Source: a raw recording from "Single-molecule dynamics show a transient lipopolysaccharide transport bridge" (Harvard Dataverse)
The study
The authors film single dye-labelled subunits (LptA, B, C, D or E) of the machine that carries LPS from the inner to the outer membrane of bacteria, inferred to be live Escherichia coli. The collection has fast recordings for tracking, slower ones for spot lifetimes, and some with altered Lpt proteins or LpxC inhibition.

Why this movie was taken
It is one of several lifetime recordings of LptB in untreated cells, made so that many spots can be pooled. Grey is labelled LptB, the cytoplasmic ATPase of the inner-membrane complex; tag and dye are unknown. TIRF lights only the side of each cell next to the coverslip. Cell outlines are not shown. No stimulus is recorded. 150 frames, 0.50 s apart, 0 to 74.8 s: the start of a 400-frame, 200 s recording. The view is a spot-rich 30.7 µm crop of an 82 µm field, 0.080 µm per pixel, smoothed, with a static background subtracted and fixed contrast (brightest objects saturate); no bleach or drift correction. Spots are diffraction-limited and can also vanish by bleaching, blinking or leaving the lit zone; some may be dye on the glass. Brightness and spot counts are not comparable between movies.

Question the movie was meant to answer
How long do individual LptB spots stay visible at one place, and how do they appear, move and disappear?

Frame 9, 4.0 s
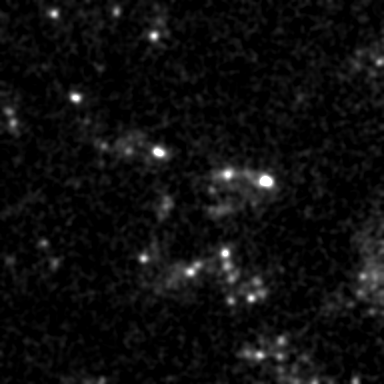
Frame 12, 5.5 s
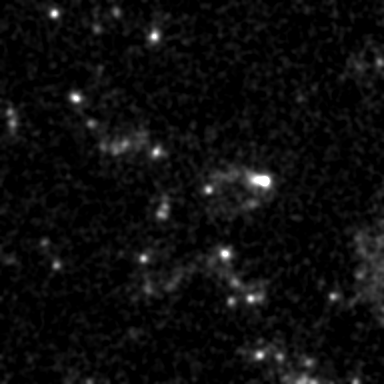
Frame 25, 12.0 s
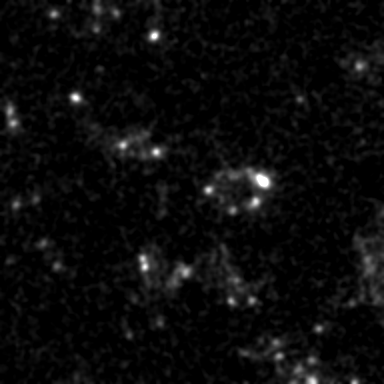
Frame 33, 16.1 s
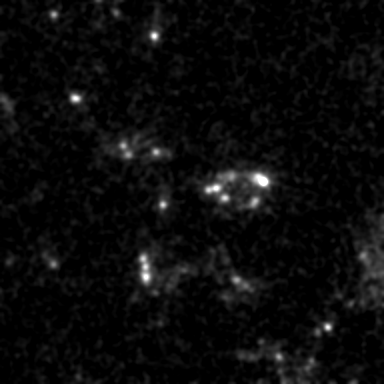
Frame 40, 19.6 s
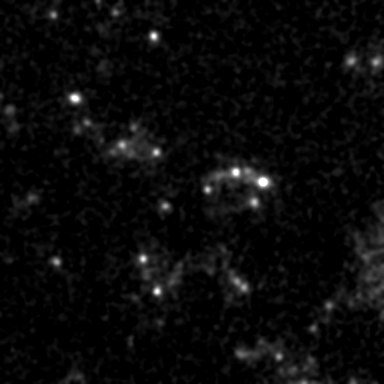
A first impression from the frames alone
LptB repeatedly re-occupies the same two places in one rod over about 70 s. Frames: one place holds a compact LptB focus at 4.0, 12.6, 19.1 and 72.3-74.8 s, agreeing by eye within about 0.15-0.2 µm, with only haze there in many panels between. A second place about 0.8 µm along the rod is bright with it at 4.0 s, near it at 2.0 s and again around 39-40 s. The elongated signal at 0.0 s spans both. This is a concrete, easily inspected case of the site reuse counted in the summary (22 returns against about 4 expected). Established: outer-membrane proteins are strongly confined, so a docking partner such as LptDE could outlast any one LptB visit. Inference: a standing outer-membrane site, or bridge stub, may repeatedly capture inner-membrane complexes. Long dye dark states, a rod end or a curved contact point could produce the same pattern.

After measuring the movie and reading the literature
Two fixed LptB return places not shown
In one strip of one bacterial cluster, glowing LptB molecules (part of the machine that carries lipopolysaccharide to the surface) came and went, but at most two of 9 to 17 visits came within 0.1 µm of the first proposed place and at most one of the second, so repeated return is not shown.

First, what is missing. Testing whether a standing outer-membrane partner recaptures LptB needs labelled LptD, depletion, fixed-cell blinking and the remaining 125 s. None was available, so cause and mechanism are untested. What could be tested is whether LptB spots in this one strip share two places.

LptB powers lipopolysaccharide export from the inner membrane. Its spots do appear at the stated times on a ridge of haze, and neither drift nor repeated frames explain them. But at most two of 9-17 episodes come within 0.1 um of the first place, and at most one of the second, across 24 detection settings.

A parked spot steps only 0.01-0.05 um between frames. The four claimed visits to place 1 are 0.14-0.20 um apart, except 4.0 s and about 72-75 s, which agree within 0.03 um. Place 2 is held from 0 to 4 s. The spot near it at 40 s is passing: it travels along the strip and parks about 0.55 um beyond. The still frames, taken alone, made that look like a return.

Redrawing 15 episodes from this strip's own haze gives as much grouping as observed: three within 0.15 um against 2.7 expected (p 0.56), and five close pairs against 3.9 (p 0.34).

Several measurements go the other way. Hand-merged visits group weakly at 0.20 um (five together, p 0.013-0.06). Of 144 correlated, uncorrected tests, 10 reach p 0.05 or less, all at 0.15-0.20 um, eight using the last position of each episode; about seven would be expected if independent. None does so at 0.10 um. Power is 99% for five visits to one site but 74% for four and 28% for three. A strong fixed site is therefore unlikely, while a loose zone or a few returns remain possible.

A spot wanders nearby at 69-71 s before one settles at place 1. A 0.33 um jump separates them, so they may be different molecules.

Movie-wide, spots recur within 0.1 um more than haze predicts in six of six movies. Few long gaps are truly dark (3 of 44 here), so flicker and fixed spots probably contribute, but the cause is untested and this does not rescue the two places.

Nearest paper opened: PMC5852019, where transient bridges impose outer-membrane organisation on Tol-Pal. The source paper could not be opened. Nothing new is established.

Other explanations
1. Standing outer-membrane dock (LptDE or bridge stub), about 12%. For: one pair at 0.03 um; weak excess at 0.15-0.20 um, mostly in last positions, as settling would give. Against: other visits 0.14-0.20 um apart; place 2 fails; no LptD label. Only a loose ~0.2 um zone survives.
2. One dye or complex relighting, about 10%. For: two foci vanish together between frames 9 and 10; movie-wide returns are strongest at short gaps. Against: 0.14-0.20 um shifts between visits; before the last visit a spot is seen nearby in 138-142, though the 0.33 um jump from 142 to 143 means it may not be the same molecule.
3. Curved or brightest edge, about 6%. For: foci lie along the ridge. Against: haze falls smoothly along it with no peak at place 1.
4. Drift, splice, scaling, under 2%: excluded by; clipped pixels were left out of the two-peak fits.
5. Movie-wide excess: flicker and fixed spots probably contribute much, as few gaps are dark; repeated capture not excluded.

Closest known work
Nearest opened: PMC5852019 (passages). In E. coli, inner-membrane Tol-Pal proteins take on the organisation of colicin-bound outer-membrane proteins through transient bridges; the authors suggest LPS secretion as another case. Same idea as the reader's dock; different system and no repeated-visit test.
PMC5147803 (passages): FepA confined to 0.18 um and TonB to 0.27 um radius; similar to the scatter here, different proteins.
PMC3520911 (passages): blinking makes one molecule appear repeatedly; photoactivatable proteins.
PMC3774629 (passages): stuck dye gives immobile TIRF spots; mammalian cells.
PMC12644819, PMC11458178 (passages): cite the source paper; nothing on site reuse in passages shown. PMC10794137 (opened, no match). PMC10842706 (not openable).
Left as new: nothing established.

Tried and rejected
Sub-pixel fits, kymograph (10), precision and drift (13), haze redraw (18), power (22), hand-merged visits (28), two-peak fits and rolling circles (34: 3-8 'bouts' per 0.16 um circle from 0.16 to 1.44 um along the strip, so these places do not stand out), and 24-setting sensitivity test (38). Rejected: return to place 2; drift; splice. Not accepted: docking as cause of the six-movie excess.

Could processing have made it? Smoothing and projection widen and overlap spots (frames 1-3 are two foci seen as one bar), and projection can put different depths at one x,y. The still-frame excerpt made a passing spot look like a return, because 39-40 s was shown without 41-42 s. The haze map averages in dim moving molecules, and averaging positions over an episode blurs moving visits; first and last positions were therefore also tested. Episode linking and merging change counts from 9 to 17. Only 75 of 200 s was available.

